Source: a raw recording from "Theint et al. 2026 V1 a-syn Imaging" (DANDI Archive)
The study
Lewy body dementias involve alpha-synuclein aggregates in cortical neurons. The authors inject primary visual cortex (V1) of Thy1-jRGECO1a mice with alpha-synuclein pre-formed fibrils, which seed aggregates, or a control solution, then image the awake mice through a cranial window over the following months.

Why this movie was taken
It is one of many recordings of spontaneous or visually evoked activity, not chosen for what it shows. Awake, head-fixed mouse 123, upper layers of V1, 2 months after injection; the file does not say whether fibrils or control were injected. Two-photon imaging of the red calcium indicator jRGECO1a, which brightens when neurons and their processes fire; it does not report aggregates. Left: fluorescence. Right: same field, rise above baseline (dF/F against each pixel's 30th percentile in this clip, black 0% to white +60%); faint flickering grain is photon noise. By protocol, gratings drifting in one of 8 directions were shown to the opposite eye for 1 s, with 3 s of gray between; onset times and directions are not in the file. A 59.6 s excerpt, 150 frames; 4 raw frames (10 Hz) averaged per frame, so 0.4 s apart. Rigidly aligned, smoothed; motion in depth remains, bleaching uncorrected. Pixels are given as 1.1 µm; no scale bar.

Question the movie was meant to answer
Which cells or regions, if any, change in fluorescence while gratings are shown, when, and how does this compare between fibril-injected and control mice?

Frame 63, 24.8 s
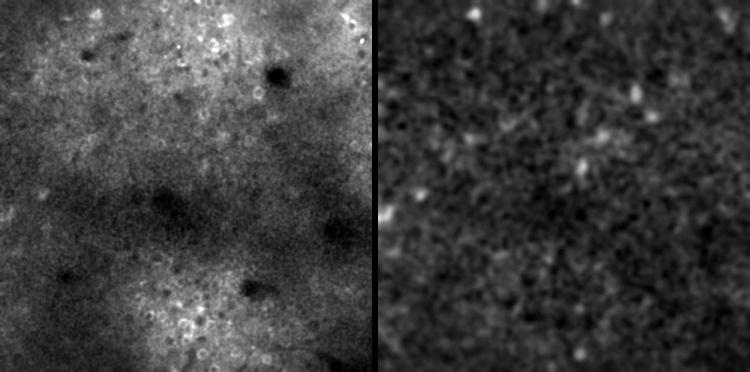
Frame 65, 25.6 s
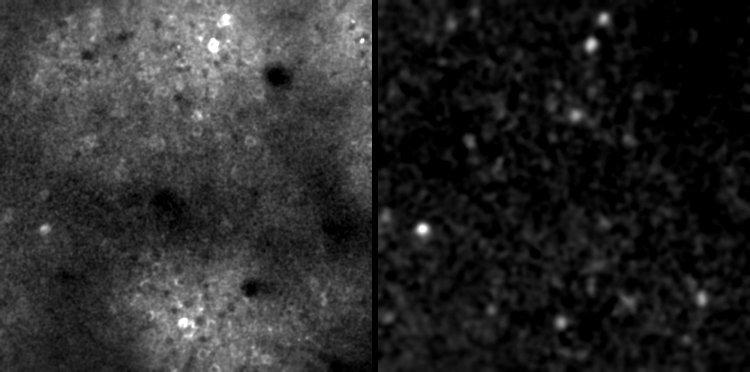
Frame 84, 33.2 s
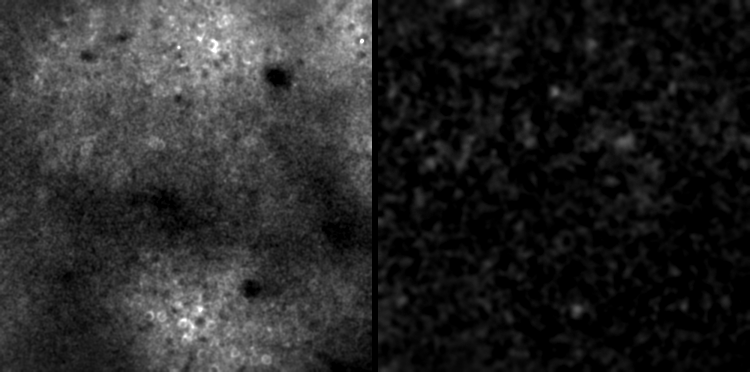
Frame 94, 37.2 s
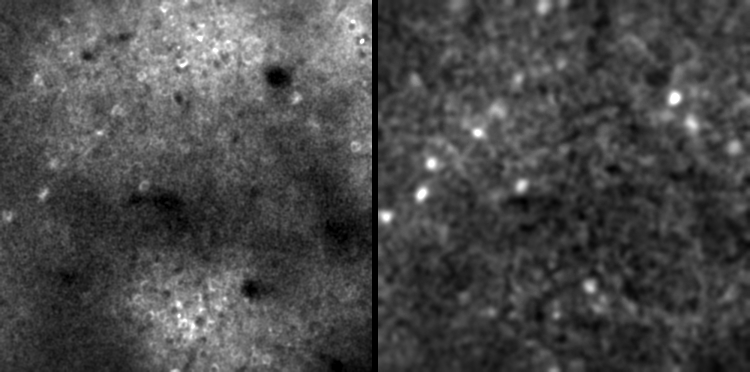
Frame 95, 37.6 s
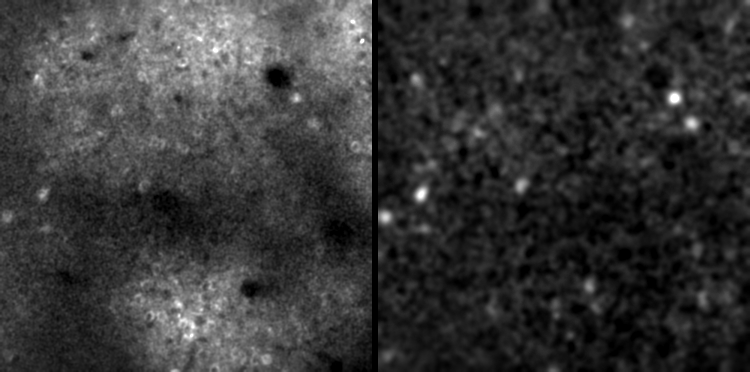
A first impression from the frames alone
A recurring ensemble that does not keep time with the gratings. Seen: at 34.0 and 47.6 s nearly the same set is raised: the above-band neuron, the band-end flank neuron, a cell at the extreme flank edge, a weak cell just inside them, and faintly the upper-flank and upper-edge neurons. The interval is 13.6 s, which is not a whole number of 4 s cycles. The first three cells are also up together at 24.8 s. By my notes, the above-band neuron returns with flank cells at 51.2 and 59.2 s. These events fall at about 0.8, 2.0, 3.6, 3.2 and 3.2 s of the cycle. Established: cortical ensembles recur spontaneously as well as under visual drive. Inference: this group may be linked by recurrent connections or a shared internal input (arousal, running), unlike the 32 s repeats, which fit a fixed stimulus order. My notes treated most repeats as visual; this one argues for a second kind.

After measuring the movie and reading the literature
Co-firing neurons; independence from gratings untested
Three nerve cells in a mouse's visual cortex light up together about seven times in a minute, more often than shuffled timing predicts, but seven events without known stimulus times cannot show whether the gratings drive them.

The test this claim needs, aligning the events to grating onset and direction, cannot be run: neither is in the file. Same-day black-screen recordings of these cells were also not available.

What is seen: three cells, one above the dark band (A), one at its left end (B), one at the left edge (E), brighten together as soma-sized spots. Seven joint events stand above noise: 3.6, 8.0 (weak in A), 24.8, 34.0-34.4, 47.6, 51.2 and 59.2 s; the reader missed the first two. Pair correlations of 0.38-0.49 exceed shuffles of whole 4 s cycles and survive removing the cycle average and field brightness. Because the trio was chosen for co-firing, these p values flatter it.

Timing is undecided. Six of seven events lie in one half of the cycle, but allowing for choice of that half gives p 0.38; other clustering tests range from 0.014 to 0.21, and of the single cells only E reaches 0.05. Seven events would usually miss locking with 0.8 s jitter (power 0.28), so neither locking nor independence is shown. The 13.6 s interval rests on one pair. All seven joint peaks do fall on upswings of the whole field (99.3rd percentile of shifted times), and the field follows the 4 s cycle. That links the trio to a common signal, visual or arousal.

One result favours the reader. With the trio and neighbours left out, the rest of the field at 34.4 s resembles 3.6, 47.6 and 51.2 s (r 0.34-0.56), and the events repeat beyond phase-matched shuffles (p 0.0024). Without 34.4 s this is lost (p 0.26), and 8.0, 24.8 and 59.2 s do not match. A repeated direction could do the same.

Distant pairs exceed z=3 about seven times more often than shuffles predict here, with excess in five of five other movies, two with a black screen. Quiet spots show a smaller excess (0.16-0.44% against 0.1%).

Could processing create it? Alignment and local subtraction do not explain soma-shaped events, but sharpness dips at 34.4 and 59.2 s, so focus may contribute there. Averaging to 0.4 s blurs onset by up to one frame, and a 59.6 s excerpt limits the event count.

Best guess: ordinary correlated variability (inference, about 65%). Cause and connectivity are untested. The source paper was unreadable. The nearest opened work, PMC8376248, already shows V1 ensembles with gratings and a static screen; PMC13012721 shows correlations beyond grating responses. Nothing new in kind remains, and nothing bears on fibrils.

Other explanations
1. Grating-independent ensemble (the reader's). For: excess co-firing; with A, B, E and neighbours excluded, the population at 34.4 s resembles 3.6 (r 0.49), 47.6 (0.56) and 51.2 s (0.34), against a 99th percentile of 0.34; black-screen movies also show pair excess. Against: 24.8, 8.0 and 59.2 s do not share that pattern; without 34.4 s the repeat is not significant (p 0.26). Connectivity not measured. About 15%.
2. Shared stimulus tuning alone. For: cycle shuffles do not remove it, and a repeated direction could produce the population match at 3.6, 34.4, 47.6 and 51.2 s. Against: near-successive cycles 11 and 12 (47.6, 51.2 s) and different delays. About 10% as sole cause.
3. Arousal or running. For: joint peaks on field upswings; B follows the field (r 0.53). Against: A 0.10 and E 0.29; coupling remains after field regression. Pupil and running unavailable. About 7% as sole cause.
4. Motion, focus or shared noise. For: negative correlation with sharpness, dips at 34.4 and 59.2 s, small excess in quiet spots. Against: shifts under 0.4 px; no comparable dip at 24.8, 47.6 or 51.2 s; spots are soma-shaped. About 3%.
Selection from about 141 candidates explains the trio's rank, not the field-wide excess.

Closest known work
Nearest: PMC8376248 (Long-term stability of cortical ensembles, eLife 2021; passages opened). Same: awake mouse V1 two-photon, groups co-firing beyond shuffles with drifting gratings and with a static screen. Differs: GCaMP, one grating direction, known stimulus times, running recorded, repeated sessions. Left as new here: nothing of kind, only one more example in a jRGECO1a mouse of unknown treatment.
PMC13012721 (Visual information is broadcast among cortical areas in discrete channels, eLife 2026; passages opened). Same: V1 pairs stay correlated after removing the mean grating response, more for similar tuning; the authors argue arousal does not explain it. Differs: known trials, thousands of cells.
PMC8643497 (Cortical circuit dysfunction in a mouse model of alpha-synucleinopathy, 2021; passages opened). Same: fibril seeding and pairwise correlations in awake cortex, raised during whisking. Differs: somatosensory cortex, striatal injection, 9 months.
PMC11015011 (Stimulus encoding by specific inactivation of cortical neurons, 2024; abstract only): stimulus-linked V1 ensembles.

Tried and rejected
- My first draft said six of seven events in one half-cycle refuted independence. The scan-corrected test gave p 0.38, so that is withdrawn. The 29 of 33 single-cell onsets in 2.8-1.2 s cover 7 of 10 time bins (70% expected; p 0.015 with the window chosen afterwards and cells not independent).
- First B trace, scaled by whole-trace spread, hid its transients; redone with frame-difference noise.
- '32 s repeats': population similarity peaks at many multiples of 4 s (20 s 0.082, 32 s 0.066-0.078); A's and the trio's times shifted by 32 s match at only -0.12 to 0.11. A fixed 8-direction order is not shown.
- One constant assembly: members vary. The cell at x 363, y 52 is silent at 3.6, 8.0 and 24.8 s and near noise at 59.2 s; the cell at x 268, y 304 is strong at 3.6, 34.0, 51.2 and 59.2 s, weak at 24.8 and 47.6 s.
- Grating onset from recording start: field peaks at raw-time phase 3.2 s here, 3.8-0.2 s in the three other grating movies; not accurate enough.

